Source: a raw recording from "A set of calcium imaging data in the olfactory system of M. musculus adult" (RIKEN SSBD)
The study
Two-photon GCaMP imaging in living adult mice, at several stages of the olfactory system (sensory neuron cell bodies, their axon terminals in glomeruli, mitral/tufted cells). The collection compares activity during different nasal airflows and during odors at several dilutions. This is one recording of many, not chosen for what it shows.

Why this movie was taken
It belongs to a benzaldehyde/ethyl hexanoate mixture series recorded with periodic or continuous airflow. Here the label reads as mixture 'BZehx' 1:10000 (proportions unknown) with continuous airflow in place of sniff pulses; the odor itself may be pulsed. Filmed: olfactory bulb mitral/tufted cells, probably dendrites in glomeruli (inferred); GCaMP variant not recorded. Both panels show the same 509 x 24 µm strip. Top: fluorescence in gray. Bottom: dF/F against the mean of 41-46 s, blurred; black no change, red +30%, yellow +80%, white +150% or more, blue -25%, cyan -50%. Frames are 0.106 s apart, each the mean of 3 scans, covering 41.0-60.8 s of 315 s. Stimulus times are not recorded; the first of six presentations is inferred at about 48 s from sampled trials of the series. No motion or bleaching correction.

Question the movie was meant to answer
Does mitral/tufted cell fluorescence change around the inferred odor time under continuous airflow and, if so, where, when and in which direction?

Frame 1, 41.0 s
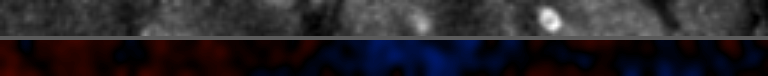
Mitral and tufted cells, the output neurons of the olfactory bulb, appear to be resting with uneven ongoing activity. Each typically sends its main dendrite into one glomerulus, where axons of sensory neurons sharing one receptor type release glutamate onto it; calcium then enters the dendrite and GCaMP brightens. Periglomerular, short-axon and granule cells inhibit these neurons, so an odor can excite some glomeruli and suppress others.

The strip crosses several textured patches tens of micrometres wide, probably dendritic tufts in glomeruli, divided by darker gaps that may be vessels or unlabelled cells and glia. One roughly 14 µm body has a bright rim and dimmer centre, as expected of a soma with GCaMP kept out of its nucleus, perhaps a tufted cell; its brightness alone does not show that it is firing.

Relative to the 41–46 s mean, the patch holding a smaller bright spot sits modestly below average, while the tissue on its far side from the ring-shaped cell is slightly above. This probably reflects spontaneous fluctuation, though slight tissue motion could contribute. The experiment asks whether odor changes these cells when steady airflow replaces sniff-like pulses, which normally package sensory input rhythmically. The inferred odor time is still about 7 s away.

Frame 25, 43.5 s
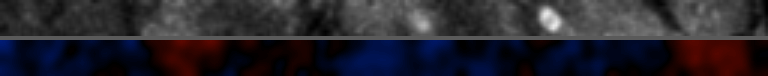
The presumed dendritic tufts are still fluctuating around baseline, with no sustained excitation or suppression. The patch with the small bright spot, below average at 41.0 s, is above average by 41.4 s and below again at 43.5 s, so its earlier dimness was not a lasting state of low activity. The tissue between the ring-shaped cell and the dark gap also changes sign repeatedly, within about 0.4 s and by only modest amounts.

At 42.7 s that tissue dims while the patch across the gap brightens. A border that follows anatomy would fit separate glomerular tufts, each driven by its own receptor neurons and local inhibition, with spontaneous bursts probably adding calcium. But reversals this fast are near the limit of GCaMP's decay, and breathing- or pulse-related motion or detection noise could contribute. The ring-shaped cell keeps its bright rim and dimmer centre, with no clear transient. A convincing odor response will need to outlast and exceed this flicker.

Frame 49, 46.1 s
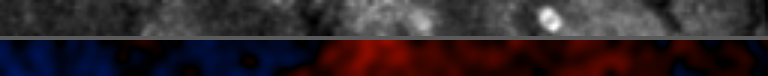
The output neurons' presumed tufts are still fluctuating without a sustained response, but neighbouring tufts sometimes rise together. The patch holding the small bright spot, below average at 43.5 s, is mildly above at 44.0 and 44.8 s, falls back after each, and reaches its strongest rise of this interval at 46.1 s, still under +30%. At 44.0 and 46.1 s the rise extends past the ring-shaped cell, so these are not always independent glomerular events. At 46.1 s the tissue on the other side of the broad dark gap is slightly below average.

Shared bursts, perhaps spread by external tufted cells and short-axon cell networks, could synchronise neighbouring glomeruli. Opposite dimming could reflect lateral inhibition, but a small tilt or shift of the bulb would also change several patches at once, and nothing here separates these. At 46.1 s, about 2 s before the inferred odor time, this single rise is most safely read as ongoing activity or motion unless it persists.

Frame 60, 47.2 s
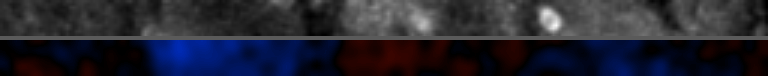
The rise at 46.1 s did not persist, so it was not the start of an odor response: the tuft with the small bright spot falls slightly below average by 46.5 s and is only mildly above again at 47.0–47.2 s. The tissue beyond the ring-shaped cell also reverses repeatedly, while that cell shows no large transient.

The clearest change is in the presumed tuft across the broad dark gap. It is mildly above average at 46.7 s, slips below at 47.0 s and reaches its deepest dip at 47.2 s, about −10% averaged over the patch, with edges that roughly follow the tissue. Neighbouring patches are flat or slightly raised at that moment. If this is calcium, inhibition by periglomerular or short-axon cells, or a lull in sensory input, may have interrupted tonic firing, leaving calcium to be pumped out. The tissue stays in place sideways, so only a local focus change would mimic it. The inferred odor time is approximate, so early suppression is possible, but one brief dip cannot show it.

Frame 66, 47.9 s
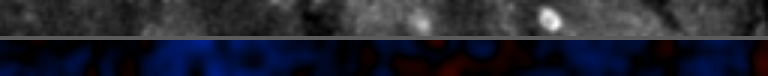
The output neurons still show no sustained odor response, and the presumed suppression across the broad dark gap did not hold. That tuft recovers through 47.4–47.5 s, is mildly above average at 47.6 s, and is about 5% below again by 47.8–47.9 s, which weakens the earlier idea of early odor-driven inhibition.

The strongest rise is in the tissue beyond that tuft, farthest from the ring-shaped cell: it starts at 47.4 s, peaks near +15% at 47.5 s, is still about +11% at 47.6 s, and is almost gone at 47.7 s. Meanwhile the small-bright-spot tuft and the tissue around the ring-shaped cell rise by 5–8% at 47.6–47.7 s, then fade by 47.9 s.

Staggered bursts in neighbouring glomeruli could produce this order. The far tuft's loss within about 0.2 s is fast for calcium clearance and GCaMP unbinding, though at so small a size noise can exaggerate it; the tissue shows no sideways movement then, so only a change of focus could add to it. With the inferred odor time arriving, this flicker is the level a response must exceed.

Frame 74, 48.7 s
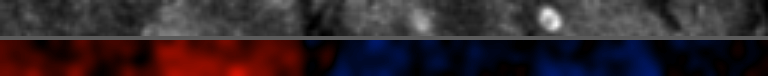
The output neurons may be starting to respond to odor, but the evidence is still a single frame. The presumed tuft across the broad dark gap flickers to about +6% at 48.2 s, fades by 48.4 s, then jumps between 48.6 and 48.7 s to about +13%, brightening across nearly its whole width and stopping at the gap. The tissue beyond it begins rising one frame earlier, to about +5%, and stays up.

Receptor axons driving many output dendrites of one glomerulus together could let calcium in this fast; GCaMP rises faster than it decays, so the speed alone does not rule out neural activity. The jump is about twice this tuft's earlier upward swings, but no greater than the brief swings of its neighbours.

Meanwhile the small-bright-spot tuft stays about 5% below average from 48.0 s, about as long as its dip around 45.5 s. Lateral inhibition is possible, as is a small tilt or bleaching. The ring-shaped cell shows no clear transient. Persistence near the inferred odor time would favour a response.

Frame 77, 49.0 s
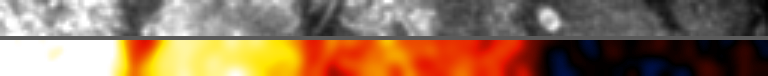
The output neurons are now strongly excited, almost certainly by odor, so the rise at 48.7 s was the foot of a real response. The tuft across the broad dark gap makes its largest jump by 48.8 s, to about +70%, then slows toward +100%. The tuft beyond it is slightly lower at 48.8 s but overtakes it, reaching or passing +150%, the top of the scale, by 49.0 s. The small-bright-spot tuft is still slightly below average at 48.8 s, just above +10% at 48.9 s and roughly +40–70% at 49.0 s, with the rise ending just short of the ring-shaped cell. That cell and the tissue past it stay near baseline.

Fixed outlines and this silent region argue against movement. Glutamate from receptor axons is probably depolarising the dendrites and opening calcium channels. Glomeruli with less sensitive receptors may be recruited later as odor builds up in the nose, though early inhibition could also delay the third tuft. Its earlier dimness was therefore neither bleaching alone nor lasting suppression.

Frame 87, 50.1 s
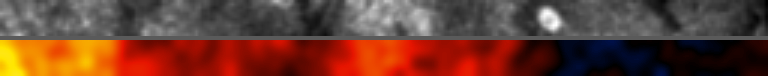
The excited output neurons are now firing in two waves, about 0.6 s apart, rather than holding a steady plateau. The two tufts across the broad dark gap ease after 49.0 s, rebound together at 49.6 s and then decline. The small-bright-spot tuft runs later, reaching about +80% at 49.3–49.4 s, dipping at 49.6 s and recovering at 49.8–49.9 s. Because this lag repeats, slow odor build-up alone no longer explains its late start; receptor-input latency or inhibition timed to each wave is more likely.

Opposite changes in neighbouring tufts and near-baseline tissue past the ring-shaped cell argue against common movement. The rhythm could come from pulsed odor, residual breathing-related airflow or bursting external tufted cells; these frames cannot separate them.

By 50.1 s the middle tuft has fallen from about +100% to +20–25%, a pace compatible with calcium clearance and fast GCaMP decay. Input or firing has probably dropped, but whether this ends the response or precedes another wave is unclear.

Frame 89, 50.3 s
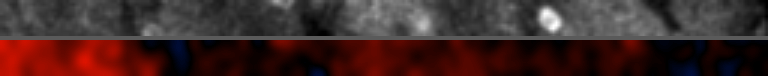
The excited output neurons are now losing calcium in all three tufts, so the odor response is fading, at least for the moment. The tuft farthest from the ring-shaped cell falls from about +60% to +20%, and the middle tuft drops from about +20% to near baseline. The small-bright-spot tuft goes from just under +40% to roughly +10%, losing about half of its signal in the first 0.1 s. The declines overlap, but the middle tuft is already nearly spent while the small-bright-spot tuft is still falling steeply, so the latter keeps its lag.

Firing has probably dropped across all three tufts, through weaker receptor input, local inhibition or both, while pumps and exchangers clear dendritic calcium. Losing over half the signal in about 0.2 s is plausible only for a fast-decaying GCaMP. The near-baseline tissue past the ring-shaped cell does not share the fall, arguing against a general brightness loss.

A strict 0.6 s rhythm would bring a third wave to the two far tufts near 50.2 s, but none appears. Drive may be ending, though a delayed wave remains possible.

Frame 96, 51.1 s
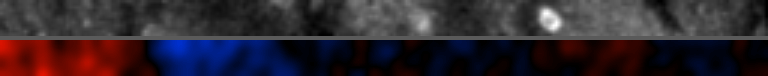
The output neurons are now split: the tuft farthest from the ring-shaped cell is still excited, while the middle tuft has dropped below its resting level. The far tuft turns up from about +20% at 50.4 s to +28% at 50.5 s, holds near +22–25% through 51.0 s, and eases to about +16% by 51.1 s. Leftover calcium clearing away would only decline, so its input or firing probably resumed before weakening.

The middle tuft turns negative at 50.4 s and deepens to about −10% by 50.8–51.1 s. This is no deeper than the brief dip at 47.2 s, but it persists for over half a second and fills the tuft's outline. Neither bleaching nor a whole-field shift easily explains such a patch beside a raised neighbour. Periglomerular or granule-cell inhibition, afterhyperpolarisation, or a drop in receptor input could silence its tonic activity; in other mice, suppressed output-neuron calcium was nearly always accompanied by reduced glutamate input (PMC8059884).

The small-bright-spot tuft hovers around baseline. Tissue past the ring-shaped cell reaches about +15–17% at 50.8–51.0 s, with that cell up about 10%, then falls back; this is larger than its earlier spontaneous swings.

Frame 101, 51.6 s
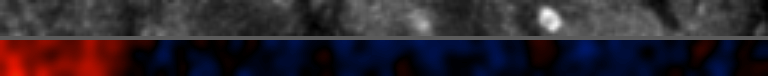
The output neurons of the far tuft are being driven again, while the middle tuft comes out of its suppression. The far tuft falls from about +16% at 51.1 s to roughly +3% at 51.3–51.4 s, then climbs to about +17% by 51.6 s. Residual calcium cannot rebound this way, so calcium entry has resumed: its late activity is intermittent rather than steady.

The middle tuft stays near −10% until 51.4 s, then rises to within a few percent of baseline by 51.5–51.6 s. Its suppression therefore lasted about 1.1 s and was reversible, which rules out bleaching as its main cause. Fading inhibition or afterhyperpolarisation, or returning receptor input, probably lets tonic firing resume. Its final rise overlaps the far tuft's rebound, so shared renewed drive may also contribute, perhaps from odor or airflow.

The small-bright-spot tuft and the tissue past the ring-shaped cell stay near or slightly below baseline, so the rebound is local. Whether it starts another wave is unclear.

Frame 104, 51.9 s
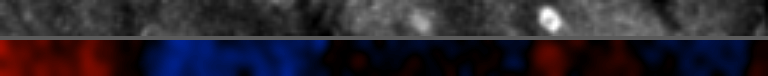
The middle tuft's output neurons are being suppressed again, so their return toward baseline at 51.6 s was only a brief release. The tuft slips to about −5% at 51.7 s and deepens to about −9% across most of its width by 51.9 s. No new excitation above baseline precedes this second dip, so afterhyperpolarisation from its own firing is a weaker explanation; renewed inhibition or a loss of tonic receptor input fits better.

The far tuft peaks near +20% at 51.7–51.8 s, then drops to roughly +10%. Its rebound therefore stays small and does not become a wave like those near 49 s. Because the middle tuft begins to fall while the far tuft is still rising, the shared renewed drive suggested at 51.6 s now looks unlikely. Far-tuft activity may recruit lateral inhibition, but timing alone cannot prove that.

The small-bright-spot tuft dips by about 7% and recovers. The ring-shaped cell's late rise, to about +9%, is no larger than its earlier fluctuations, so it is not a clear response.

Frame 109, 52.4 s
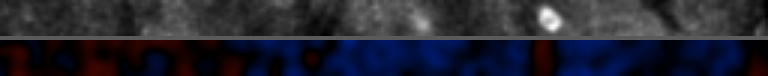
The middle tuft's output neurons are escaping their second suppression just as the far tuft's activity fades. The far tuft does not rebound after its drop at 51.9 s: it stays near +10–12% through 52.1 s, halves by 52.2 s and is only patchily above baseline by 52.4 s. The middle tuft reaches about −11% at 52.0–52.1 s, eases at 52.2 s and is around baseline by 52.4 s, a suppression of roughly 0.6 s. This mirrored timing would fit lateral inhibition that relaxes as far-tuft drive ends, but both changes are small and opposite receptor inputs could produce the same pattern.

The tissue past the ring-shaped cell and that cell rise together at 52.0 s, to about +10% and +13%, while the small-bright-spot tuft rises only about 3%; all then fall back, and both tissues dip mildly by 52.4 s. The ring-shaped cell brightens across its whole width, as it did at 50.8 s, and the tissue stays in place, so a sideways shift is an unlikely cause. The cell may share that tissue's activity, though signal spreading from it would look similar.

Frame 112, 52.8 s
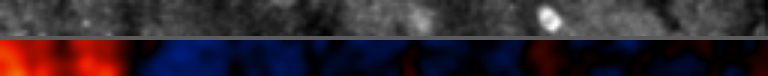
The output neurons of the far tuft are being driven again, so at 52.4 s their drive had paused rather than ended. The tuft stays only patchily above baseline at 52.5 s, rises across nearly its whole width to roughly +13% at 52.6 s, and reaches about +24%, with patches above +40%, by 52.8 s. This slightly exceeds the rebound at 51.7 s but is still far below the first waves. The rise stops at the narrow dark border with the middle tuft, as expected if fresh calcium enters the dendrites of one glomerulus. Lingering odor, pulsed receptor input or external tufted cell bursting could cause it.

The middle tuft slips to about −3% as this rise begins and −6% by 52.8 s. This is opposition again, but barely beyond its flicker, so it adds little to the case for lateral inhibition; opposite receptor inputs remain possible.

The small-bright-spot tuft stays mildly below average until 52.6 s, then eases. The ring-shaped cell stays a few percent above baseline along one edge without growing, so it still shows no clear response.

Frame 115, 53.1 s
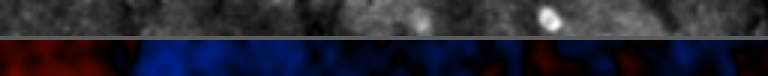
The far tuft's output neurons are losing their renewed drive, so the rebound at 52.8 s was another short burst rather than a return to the first waves. Fluorescence falls from about +24% to +15% in the first 0.1 s and to +8% in the next, then settles near +6% by 53.1 s, shrinking throughout the tuft. This is what calcium clearance and a fast-decaying GCaMP would give once firing falls.

The middle tuft does not recover as its neighbour fades: it stays below baseline and deepens slightly to about −9% by 53.1 s. At 52.4 s the two changed in mirror image, so this weakens moment-by-moment lateral inhibition from the far tuft. Slowly decaying inhibition, or reduced receptor input of the middle tuft's own, could outlast that burst.

The small-bright-spot tuft is only briefly and weakly above baseline, within its usual flicker. The ring-shaped cell's slight rise is already shrinking, from about 6% to 3%.

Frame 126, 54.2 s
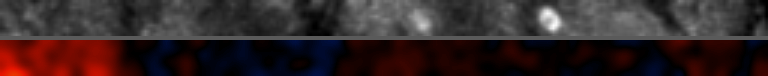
The far tuft's output neurons are now firing in short, separate bursts, so the fade at 53.1 s was another pause. The tuft rises to about +18% across its width at 53.3 s, falls to roughly +5% by 53.5 s, stays low through 54.0 s, then returns to about +18% at 54.2 s. Counting from the burst at 52.8 s, the intervals are uneven (about 0.5 and 1.0 s), which fits irregular receptor input or external tufted cell bursting better than a fixed rhythm.

The middle tuft stays near −8 to −10% through 53.5 s, then recovers unevenly to just below baseline by 54.2 s. It therefore eases while the far tuft rises, so the opposition noted at 52.8 s does not hold, and one tuft simply inhibiting the other is less likely. Its own inhibition or receptor input may be recovering.

The small-bright-spot tuft is about 5% up at 53.3 s, dips by 53.8–54.0 s and is faintly raised at 54.2 s. The tissue past the ring-shaped cell dips to about −10% at 53.3–53.4 s, with that cell slightly down. Lateral inhibition, a lull in input or focus drift could do this; the changes elsewhere at 54.2 s are far smaller than the far tuft's.

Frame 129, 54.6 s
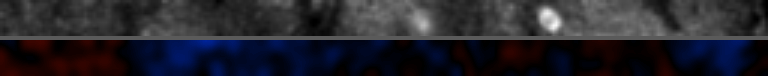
The far tuft's output neurons have ended another short burst, and the middle tuft slips back below baseline, but only slightly. The far tuft falls from about +18% at 54.2 s to roughly half that by 54.3 s, then more slowly to only patchily above baseline by 54.6 s. This is the fast-then-slow decline seen after earlier bursts, as expected when firing drops and calcium is cleared.

The middle tuft is about 1% below baseline at 54.3 s and about −5% across most of its width by 54.6 s, which is shallower than its earlier dips and close to its flicker before odor. It eased with the last burst and now falls with it, further weakening direct inhibition by the far tuft. Weak shared excitation on top of its own lasting inhibition or reduced tonic input would fit, though so small a fall may be spontaneous.

The small-bright-spot tuft slips from faintly raised to slightly below baseline, and tissue beyond the oblique dark gap past the ring-shaped cell also dims by about 5% at 54.6 s, so slight tilt may add to these dips.

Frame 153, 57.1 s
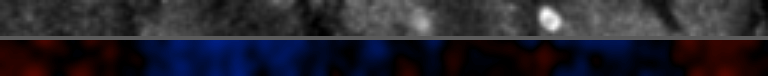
Output neurons outside the odor-excited tufts have fired: the tissue just past the ring-shaped cell, nearly silent during the strong odor waves, rises to about +16–18% at 56.1–56.2 s. It was about 9% below average at 55.0 s and only slightly below at 55.8 s, and it is back near baseline by 56.7 s. The rise stops at the oblique dark gap, beyond which tissue is mildly dim, so this patch is probably a separate glomerular tuft. It matches the size of its rise at 50.8 s, and coming some 7 s after the main response it fits a spontaneous burst or rebound from inhibition better than direct odor drive.

The ring-shaped cell brightens with it, by about 14%, as it did at 50.8 and 52.0 s. This recurring pairing fits a tufted cell feeding that tuft, but signal spread from the tissue could also produce it.

The far tuft gives two small bursts, about +12–13% at 55.2 and 55.7–55.9 s, then fades. The middle tuft is near baseline at 55.0 s, about −9% at 55.2 s, near baseline again at 56.2 s, and −7 to −9% at 56.7–57.1 s. Its dips therefore recur well after the excitation rather than forming one continuous suppression.

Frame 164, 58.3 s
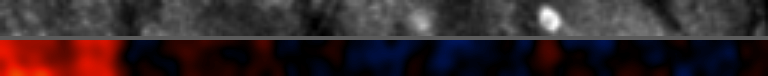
The far tuft's output neurons have fired another separate burst, from a resting state this time. The tuft rises only to about +7% at 57.5 s, sits at or slightly below baseline at 57.7–58.0 s, then jumps to about +23% across its width by 58.3 s, with patches near +30–40%, stopping at the narrow dark border. Since its earlier calcium had cleared, this needs new entry, probably through fresh receptor input or external tufted cell bursting. A brief rise near +15% also occurred before odor, so this late one may be spontaneous, though it is larger.

The middle tuft eases from about −9% at 57.5 s to near baseline at 57.7–57.8 s, dips to −6% at 58.0 s and is about 2% above baseline at 58.3 s. Slow bleaching therefore cannot explain much of its suppression. It deepens during the far tuft's weak rise but eases during the strong one, so neither simple inhibition nor shared drive fits both.

The ring-shaped cell stays about 5% raised while its neighbouring tissue hovers around baseline, so the cell also carries a small, slower change that the tissue does not share.

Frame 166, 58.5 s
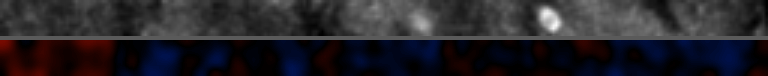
The far tuft's output neurons have ended their burst almost as quickly as they began it: the tuft falls from about +23% at 58.3 s to roughly +16% at 58.4 s, and is only patchily above baseline, near +5%, by 58.5 s. Firing has probably dropped while pumps and exchangers clear dendritic calcium. Losing more than half the signal in 0.2 s again requires a fast-decaying GCaMP. The short burst fits brief receptor input or external tufted cell bursting better than steady lingering odor drive.

The middle tuft slips from about 2% above baseline to about 2% below it. Weak shared drive may be ending in both tufts, but this small fall is within its usual flicker, and slight tilt could contribute. The far tuft's larger loss is harder to explain that way.

The ring-shaped cell returns close to baseline while neighbouring tissue is briefly faintly raised at 58.4 s; both changes are too small to bear on whether the two are linked.

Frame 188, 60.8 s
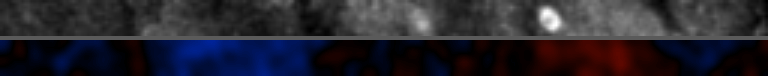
The output neurons are back to weak, irregular activity, and the strong odor response has not returned. The far tuft gives two small bursts, about +11% at 59.0 s and +14% at 59.5 s, with a return to near baseline between them, and is around baseline from 60.0 s, so its bursts have dwindled.

The middle tuft dips to about −8% at 59.0 s, is mostly close to baseline from 59.2 to 60.1 s, and falls to about −8% again at 60.8 s, with the far tuft quiet. Local inhibition or a lull in tonic receptor input could do this without far-tuft excitation; since a similar dip preceded odor, this one need not be odor-driven.

The tissue past the ring-shaped cell rises to about +7% at 60.8 s, together with that cell at about +6%. This is a small repeat of the pairing at 56.2 s, within the usual range of both. Beyond the oblique gap, tissue swings from about +15% at 59.5 s to −8% at 60.1 s, marking the size of spontaneous or motion-related flicker. Only the waves near 49 s clearly exceed it in strength.

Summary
Mitral and tufted cells carry the olfactory bulb's output. In a glomerulus, receptor axons excite their dendrites while periglomerular and other interneurons inhibit them; GCaMP reports the resulting calcium. From 41.0 to 48.5 s the presumed tufts only flickered, within about 15% of baseline. At 48.6–48.7 s the middle tuft jumped, and by 49.0 s it was near +100% and the far tuft had reached or passed +150%, the top of the scale. The small-bright-spot tuft followed about 0.2 s later, while tissue past the ring-shaped cell stayed near baseline. Activity came in two waves about 0.6 s apart and had largely faded by 50.3 s. The tufts then diverged. The far tuft fired irregular bursts of about +12–28% until 59.5 s, whereas the middle tuft repeatedly fell to about −10%, with recoveries between. Because detector offset is included, the true fractional changes are larger than these. The divergence probably reflects glomerulus-specific receptor input and local inhibition, neither of which was measured. By 60.8 s only weak, mixed fluctuations remained.

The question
Largely answered. Fluorescence clearly rises near the inferred odor time: in the middle and far tufts from 48.6–48.7 s, then in the small-bright-spot tuft from 48.9–49.0 s. The increases at 48.8–49.9 s far exceed earlier flicker; the silent neighbouring tissue and a strip that stays in place to within a fraction of a micrometre argue against movement. Three other recordings of this strip show the same three tufts responding, so odor is the likely cause, although in the other continuous-airflow one the response starts about 0.7 s later. The middle tuft then decreases, most clearly at 50.5–51.4 s and 51.7–52.2 s. Single dips are no deeper than one at 47.2 s, but its average stays about 6% below baseline from 51.5 to 54 s, lower than any pre-odor second. The same tuft dips after its response in the other recordings, to about −16% with periodic airflow. Periodic airflow also imposes a strong 0.6 s rhythm before odor that is weak here, yet the odor waves here are still about 0.6 s apart. The ring-shaped cell shows no clear odor response. Stimulus times and a blank trial are missing.

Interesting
1. The small-bright-spot tuft lagged in both waves and in the decline, and dipped as the other two rebounded at 49.6 s. The onset lag of about 0.2 s recurs in all four recordings, so I am confident of it, but not of its cause. Its receptors may respond later, since glutamate input to different glomeruli varies in onset by roughly 0.1 s in awake mice (PMC8059884), or inhibition may delay it. Imaging of receptor terminals with recorded odor timing, then local GABA-receptor block, would separate these.

2. The far tuft kept bursting while the middle tuft was often suppressed, but their changes were not consistently opposite. Separate inputs or lasting local inhibition fit better than one tuft simply inhibiting the other. In other mice, suppressed output-neuron calcium nearly always came with reduced glutamate input (PMC8059884), so lost receptor drive deserves equal weight. The divergence is fairly secure, the mechanism speculative. Imaging glutamate and calcium together over all six presentations and blanks would test it.

3. The ring-shaped cell follows the tissue just past it throughout, before and after odor (correlation about 0.8), most visibly at 50.8, 52.0 and 56.2 s, but not the tissue on its other side. The pairing recurs in the other recordings. The cell may feed that tuft, but my confidence in this is only moderate because signal spread could pair them. Neuropil-subtracted traces and dye filling of the cell would test this.

